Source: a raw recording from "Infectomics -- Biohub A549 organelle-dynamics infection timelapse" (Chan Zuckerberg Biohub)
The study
Live A549 human lung adenocarcinoma cells carrying a fluorescent organelle reporter and a viral-infection sensor are imaged in 3D over time on Mantis, a combined label-free and light-sheet microscope, uninfected or infected with Zika or Dengue virus.

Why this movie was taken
It is one of 8 Zika fields (MOI 5, wells B2 and C2) for this marker, with 8 uninfected fields (B1, B3), in a collection on organelle dynamics during infection; it was not chosen for an event. Top: fluorescence, green = G3BP1 (cytosolic; gathers in stress granules), magenta = mCherry infection sensor. From general knowledge, such sensors are anchored in the endoplasmic reticulum and enter the nucleus once cut by the viral protease. Bottom: label-free phase, same field, one plane. 98 frames, 10 min apart, 15 to 31.17 h after infection (archive clock); 0.189 µm per pixel. Frames 2, 9, 32, 36, 45, 80, 86-87 and 94 are empty (black). Fluorescence is a projection that may not span the cells' depth, shown at gamma 0.7; bright parts can saturate. Bleaching, drift and focus are uncorrected. Fields of one well may overlap.

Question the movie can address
How do G3BP1 distribution, sensor location and cell shape behave over these hours, and do cells differ?

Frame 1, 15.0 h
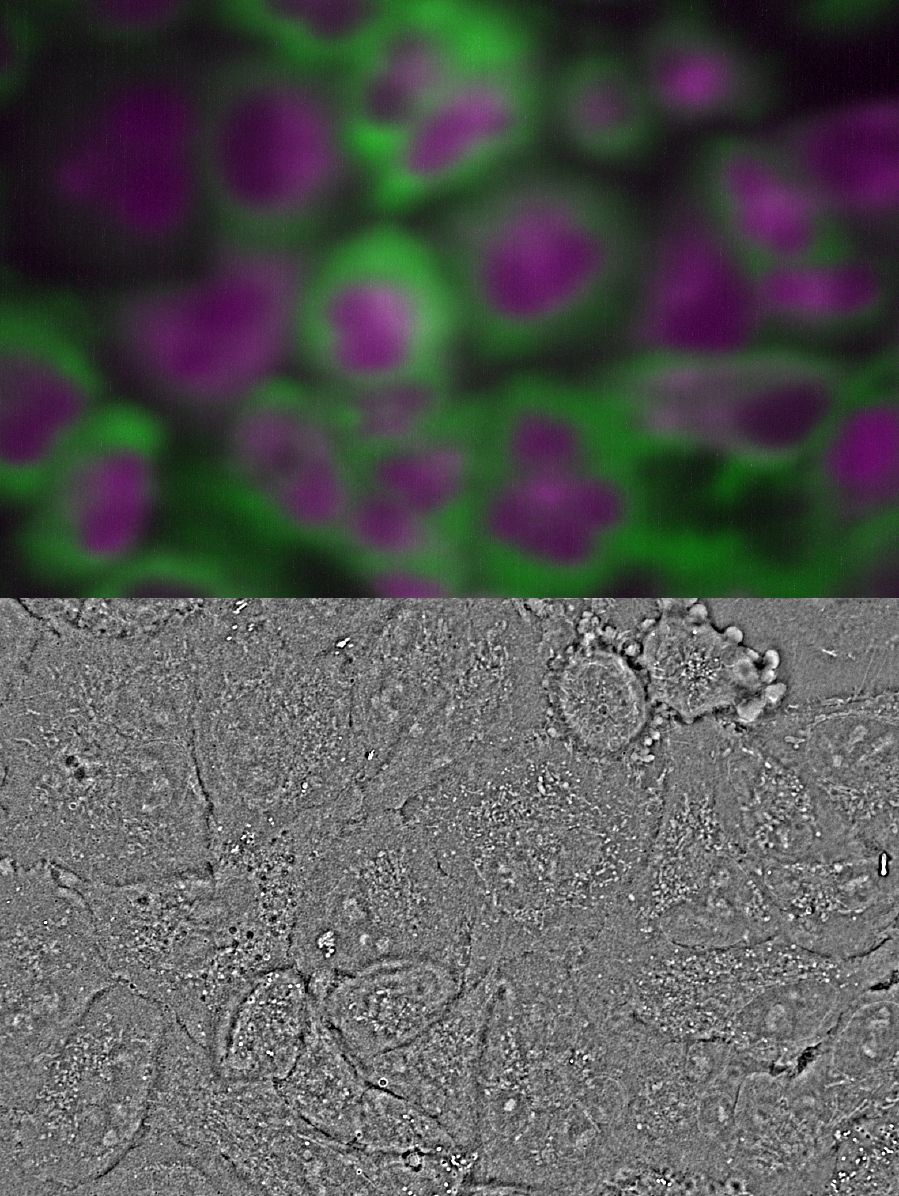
These A549 lung epithelial cells are 15 h into exposure to Zika virus, whose RNA is translated and copied on endoplasmic reticulum membranes. The viral protease cuts the viral polyprotein there, and it should also release the ER-anchored mCherry sensor to enter the nucleus. G3BP1 is an RNA-binding protein normally dispersed in the cytosol. When stress stalls translation, it condenses with untranslated mRNA into stress granules, a response that Zika dampens in other work (PMC6613768). The movie can therefore test whether protease activity, G3BP1 condensation and cell damage go together.

Most cells already hold strong nuclear sensor. In uninfected wells of the same experiment nuclei stay clearly darker than the sensor around them, so protease activity is the likely cause across much of the layer. One elongated cell on the right keeps sensor haze beside a darker nucleus, so its cleavage is probably less complete. G3BP1 forms a smooth cytosolic pool around the nuclei, with very different levels between cells; no granules are evident, but the blur could hide small ones. Several nuclei look lobed or multiple, as they also do in uninfected wells, so these shapes alone do not report infection. Most cells remain spread and in contact, whereas two neighbours at a gap in the layer are rounded and blebbing, which fits either a recent division or early death.

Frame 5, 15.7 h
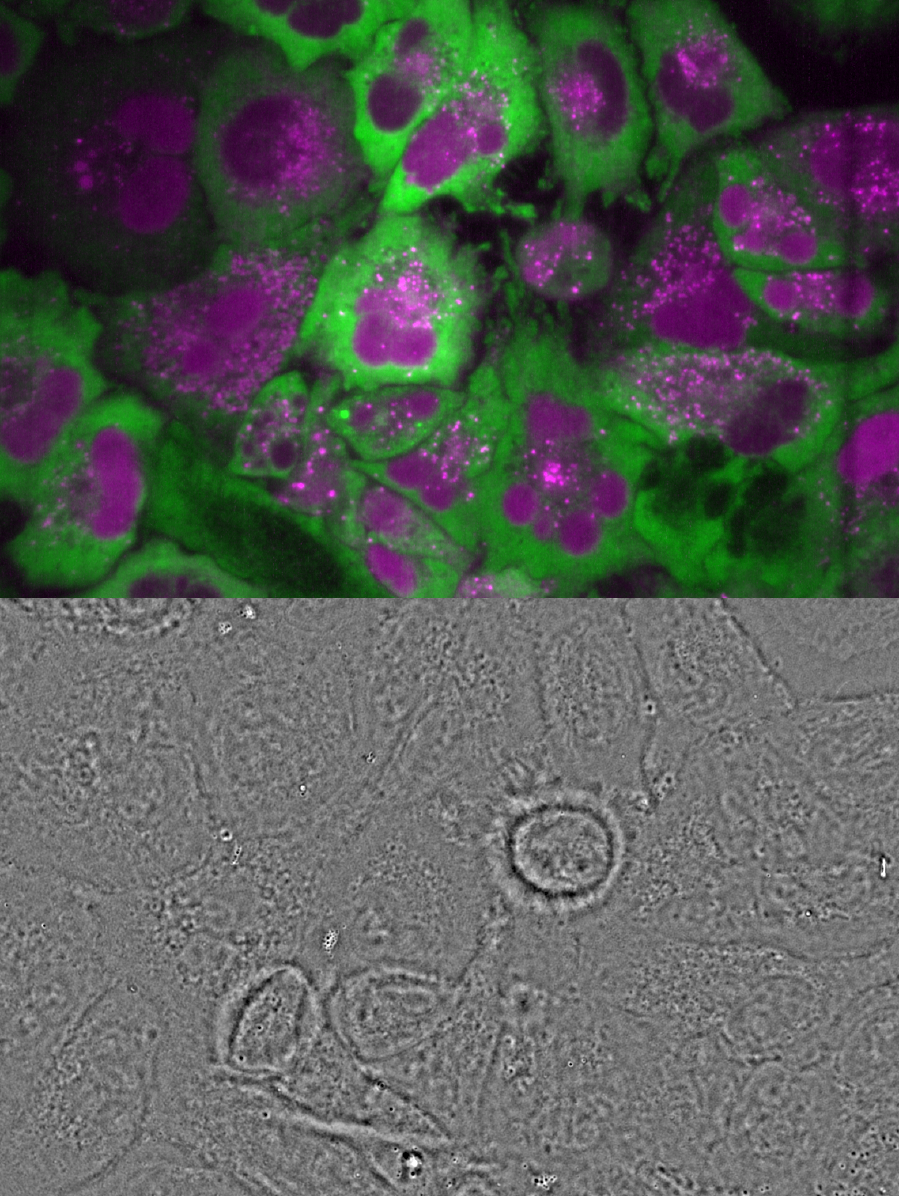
A spread cell in the middle of the layer detaches and rounds up in about 20 minutes: still flat at 15.3 h, angular at 15.5 h, a smooth sphere at 15.7 h. As it withdraws, it exposes gaps and the ragged edges of its neighbours. Mitotic entry would explain such fast, bleb-free rounding through cortical actomyosin tension and loss of adhesion, but an early death-related contraction remains possible because no chromosomes are visible.

The rounded, blebbing pair has flattened beside the gap by 15.3 h, so recent division followed by respreading is now the better reading.

Sharper focus also refines the sensor pattern: besides diffuse nuclear signal, most cells hold many mCherry puncta next to the nucleus, perhaps lysosomes retaining acid-resistant mCherry; uninfected cells have them too, so they do not report cleavage. Some nuclei are still darker than the sensor around them, as in uninfected cells: the large cell at upper left, two cells at upper right and the elongated cell on the right. Cleavage has therefore probably not gone far in these cells. G3BP1 stays largely diffuse, without widespread stress granules; one small cell gains a single bright focus at its edge by 15.5 h, which could be a condensate or an aggregate.

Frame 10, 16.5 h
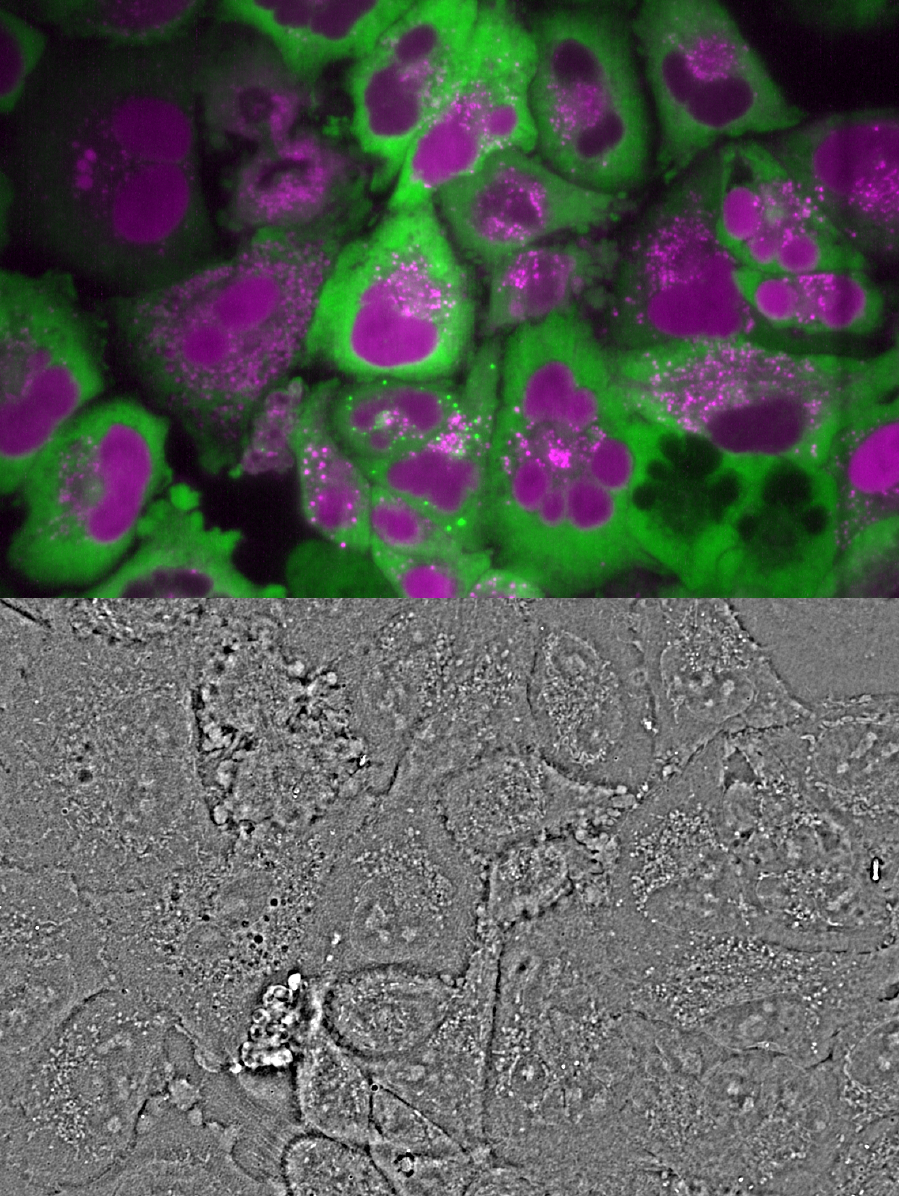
Two cells divide while infection proceeds around them. The sphere holds until 16.0 h, then elongates and blebs at 16.2 h. By 16.5 h two smaller cells lie in its place, the upper one already respreading, which supports mitosis over early death. Its neighbour at upper left follows faster: its dark nucleus blurs at 16.0 h, consistent with envelope breakdown; it is round with a dark, probably chromosomal, band at 16.2 h and blebbing in two lobes by 16.5 h, probably late division.

A small vacuolated cell instead shrinks and breaks into refractile blebs without respreading, suggesting apoptosis; whether the virus causes it is unclear.

Vacuolation begins in another cell: the upper of two neighbours on the right opens a small G3BP1-free space beside its nuclei by 16.5 h, and phase shows dark spaces there.

G3BP1 now condenses in a few adjoining small cells: sparse dots at 15.8–16.0 h become many by 16.2 h and persist, probably stress granules from stalled translation. Sharper focus at 16.2 h may exaggerate the rise. Most other cells stay diffuse, so the stress response is local. An elongated neighbour also withdraws, opening a gap.

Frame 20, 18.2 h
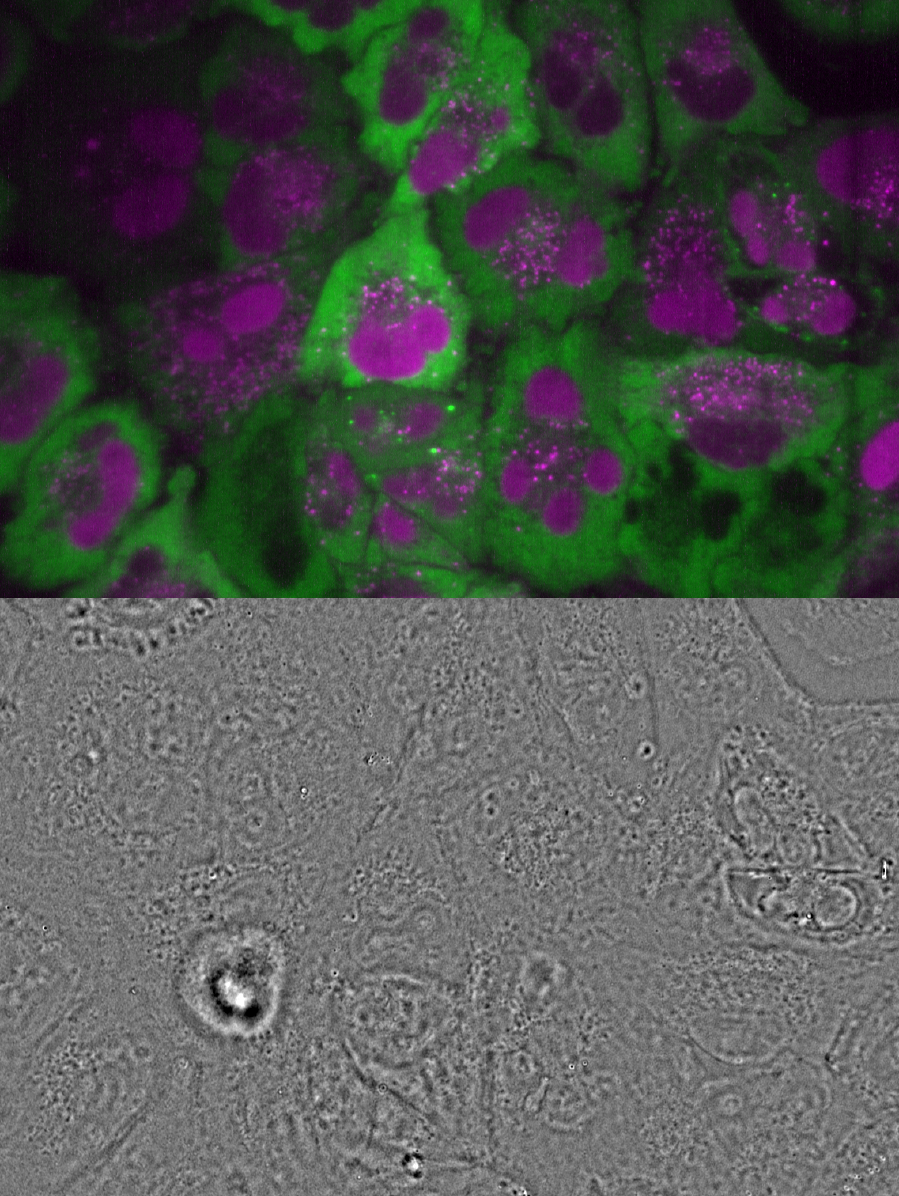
The dividing cells re-form their nuclei, and one division probably fails. In the central pair, mCherry fills both nuclei by 17.0 h, consistent with renewed import of cleaved sensor. The daughters spread, then draw together. By 17.8 h their nuclei sit side by side without a clear border, and by 18.2 h they appear to share one cytoplasm, which suggests that cytokinesis regressed before abscission, although refusion or overlap is possible. This offers one origin for multinucleate cells. The other pair stays separate, with nuclei only about half as bright as the perinuclear sensor, as in uninfected cells, so little of their sensor is cut yet.

The blebbed, probably apoptotic cell compacts and appears to be displaced above the layer, while a sensor-negative neighbour spreads into the gap by 17.7 h.

Vacuoles swell in two neighbouring sensor-positive cells on the right. The upper cell's G3BP1-free spaces enlarge from 16.7 h and the lower cell gains its own by 17.0 h; phase shows them as smooth cavities that sharpen the cell outlines. G3BP1 stays in a thin rim outside them, so it is displaced rather than leaking through the membrane. G3BP1 foci persist in the small-cell cluster through 17.8 h and appear in the upper vacuolated cell by 17.7 h; their fading at 18.2 h coincides with defocus.

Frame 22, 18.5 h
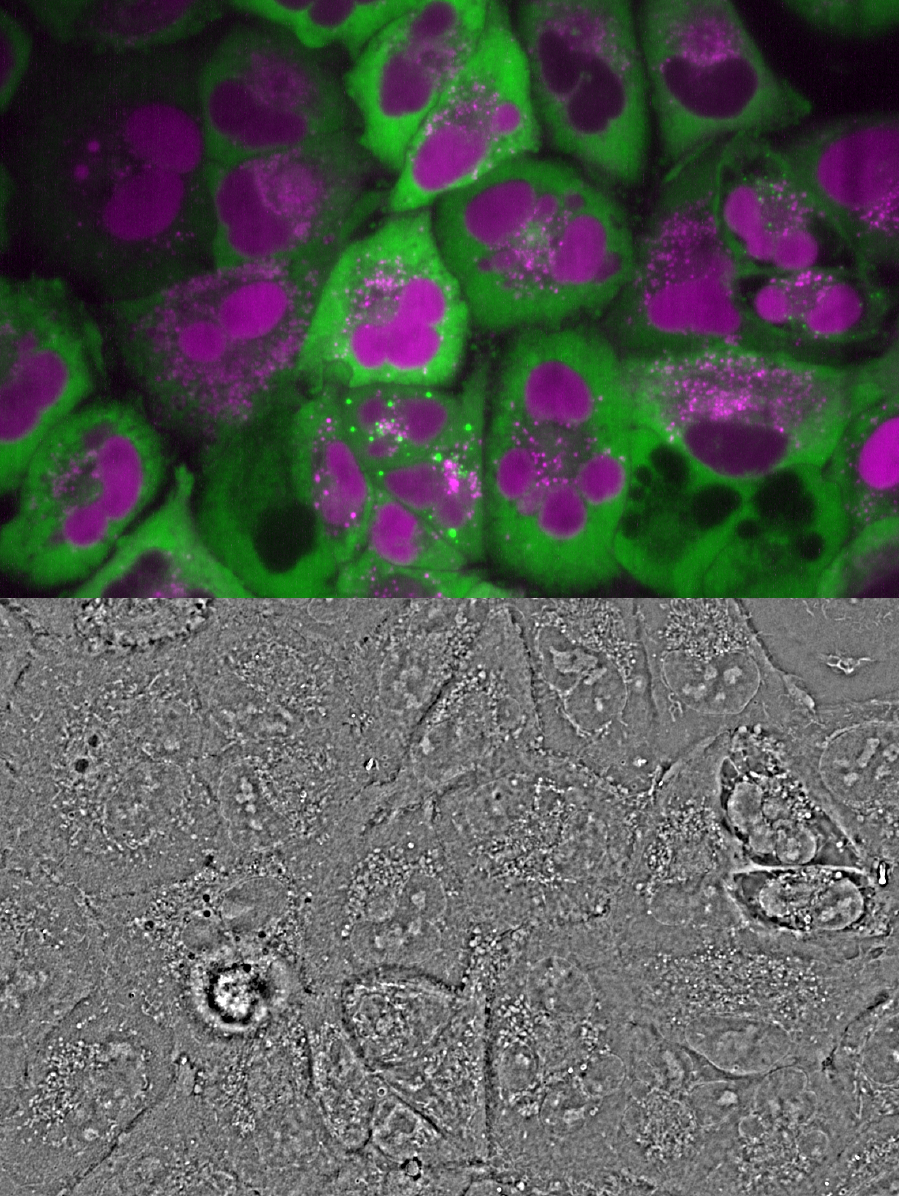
The stress response stays confined to the small-cell cluster and the vacuolated pair on the right. G3BP1 foci reappear there as sharp, round dots in the first refocused frame at 18.3 h and remain at 18.5 h, so their fading at 18.2 h was defocus, not dissolution. Larger neighbours with nuclear sensor keep G3BP1 diffuse, so sensor cleavage alone does not predict condensation.

The two vacuolated cells keep their large G3BP1-free cavities, with fine G3BP1 dots clear in the upper one. Their nuclei retain bright mCherry and a G3BP1 rim still surrounds the cavities, so the nuclear envelope and plasma membrane are probably intact. Vacuolation and condensation can therefore occur in the same cell.

Sharper focus also shows small sensor-positive bodies beside the two main nuclei of the central cell, the product of the failed division. They are probably micronuclei that still import protein, pointing to faulty chromosome segregation. Two sensor-negative cells contain clusters of G3BP1-excluding compartments, probably multilobed or multiple nuclei like those common in uninfected wells. Because they carry no mCherry, their infection status cannot be read.

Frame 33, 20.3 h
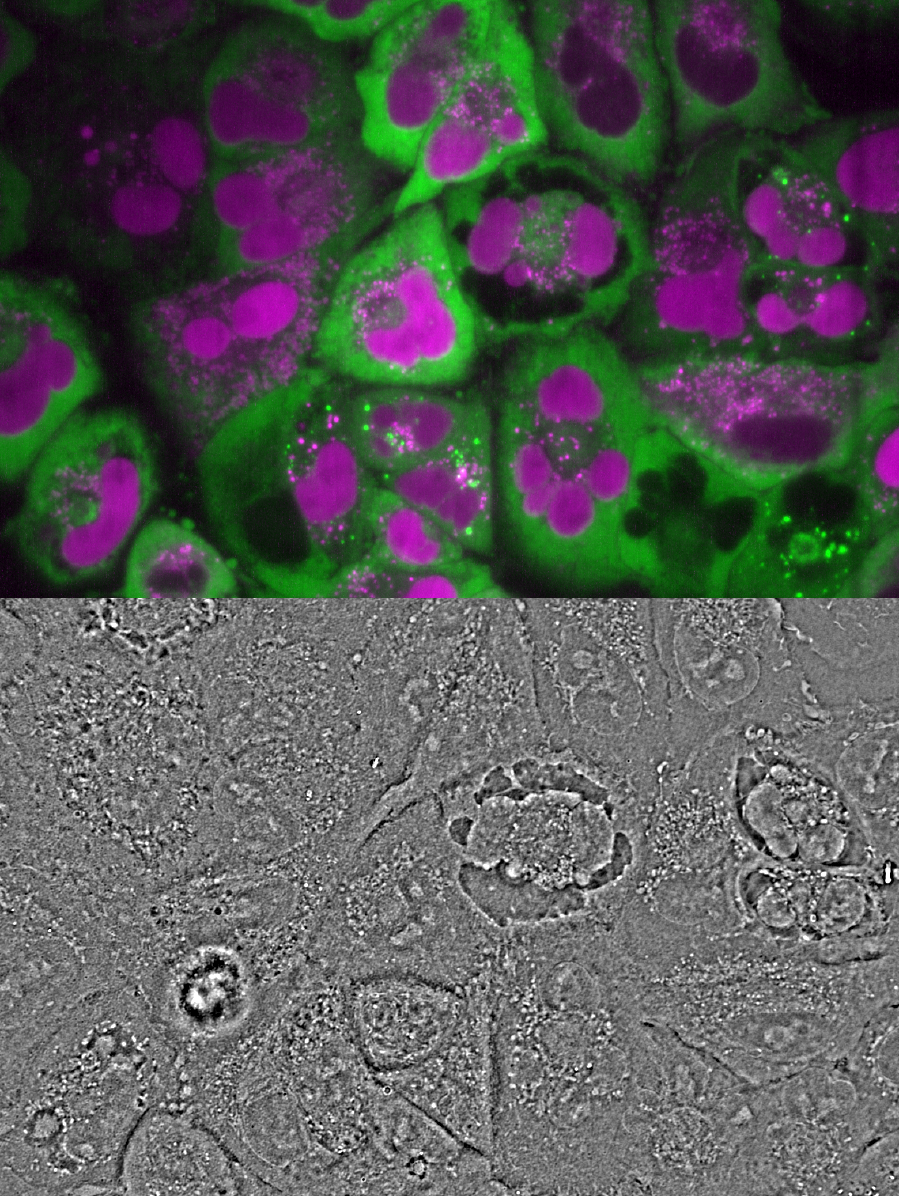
Vacuolation spreads: the two-nucleus central cell fills with vacuoles like those in the right-hand pair. Small G3BP1-free spaces are visible by 19.2 h; at 19.3 h phase shows them at the margin, and by 20.3 h they have enlarged and merged into a near-complete ring, crowding nuclei and granular organelles centrally. Zika is known to cause ER-derived vacuolation and paraptosis-like death (reviewed in PMC9555206), a likely explanation, but macropinosome or endosome swelling would look similar. Its nuclei keep the sensor, arguing against rupture so far. A cell at the left edge is starting too.

The sensor is now shifting in the upper-left daughters: in the lower one the nucleus rises from half the perinuclear signal at 18.0 h to about equal at 20.0 h, so cleavage and nuclear import are probably progressing here.

One sensor-negative cell abruptly condenses G3BP1 between 19.3 and 19.7 h, into large foci that persist as its diffuse pool dims.

At the lower-left gap, a spread cell rounds within 10 minutes at 19.7 h; its dark nucleus vanishes as G3BP1 enters that space, and a nuclear shadow returns by 20.3 h. Envelope breakdown and reassembly, and so mitosis, is the likely explanation, though the field edge hides whether it divided.

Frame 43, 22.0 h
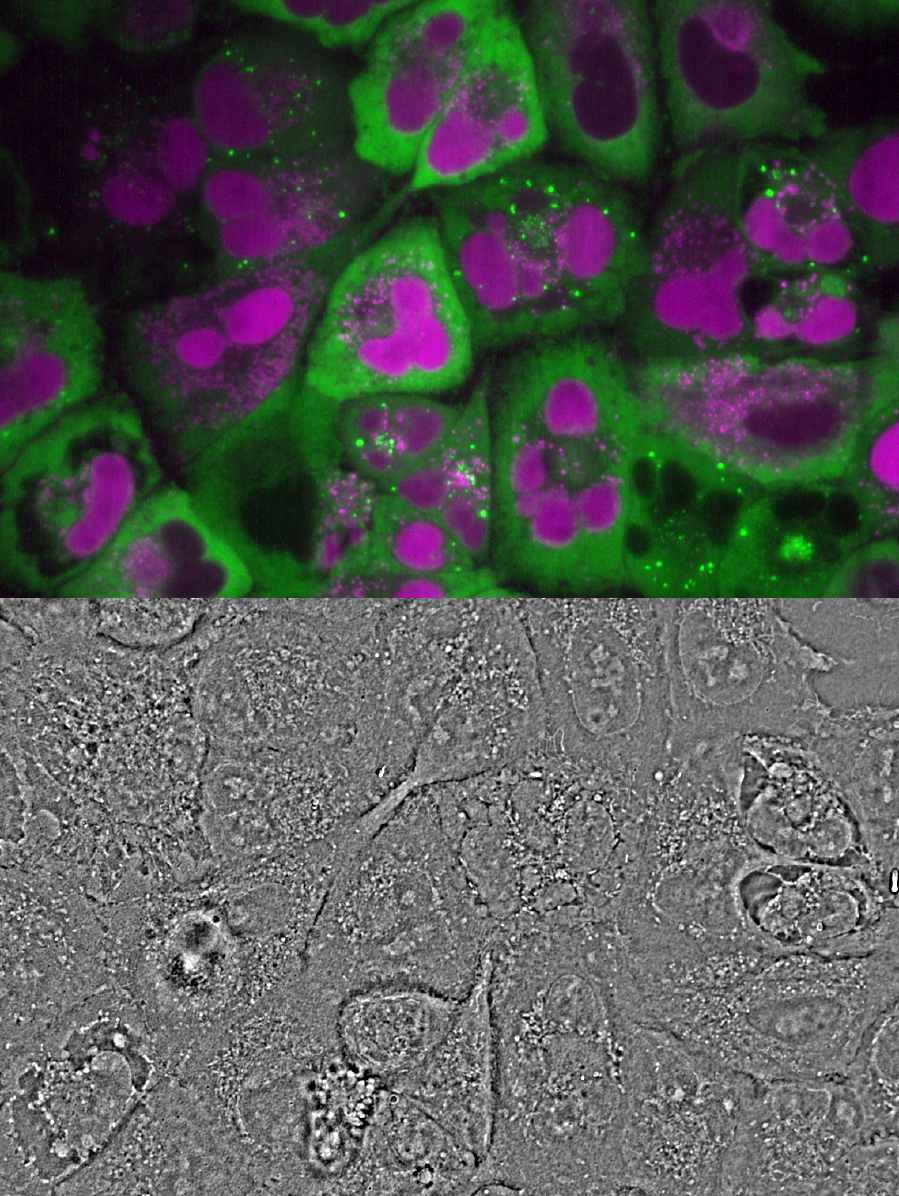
The vacuolated two-nucleus cell recovers. Its peripheral ring is still full at 20.7 h but has collapsed by 21.0 h, with G3BP1 filling that space again and the nuclei still holding the sensor. The vacuoles probably emptied outside or shrank by fluid loss. Vacuolation here is therefore reversible, at least in this cell, which argues against committed paraptosis. Vacuoles persist in the two vacuolated cells on the right and spread around the nucleus of the left-edge cell.

As the ring disappears, the recovered cell's G3BP1 foci rise from about 10 to about 50. In the same 20 minutes foci appear in the upper-left daughters and in a second sensor-negative cell, whose diffuse pool then fades, so the number of foci in the layer nearly doubles. Focus is similar and the foci persist, so stress granules probably form nearly together beyond the small-cell cluster; the shared trigger, if any, is unknown.

In that cluster, one sensor-positive cell shrinks by 21.7 h and breaks into blebs by 22.0 h, its nuclear sensor dispersed: probably apoptosis. The rounded cell near the lower-left gap respreads with an enlarging, lobed nucleus that holds little sensor, as expected soon after mitosis.

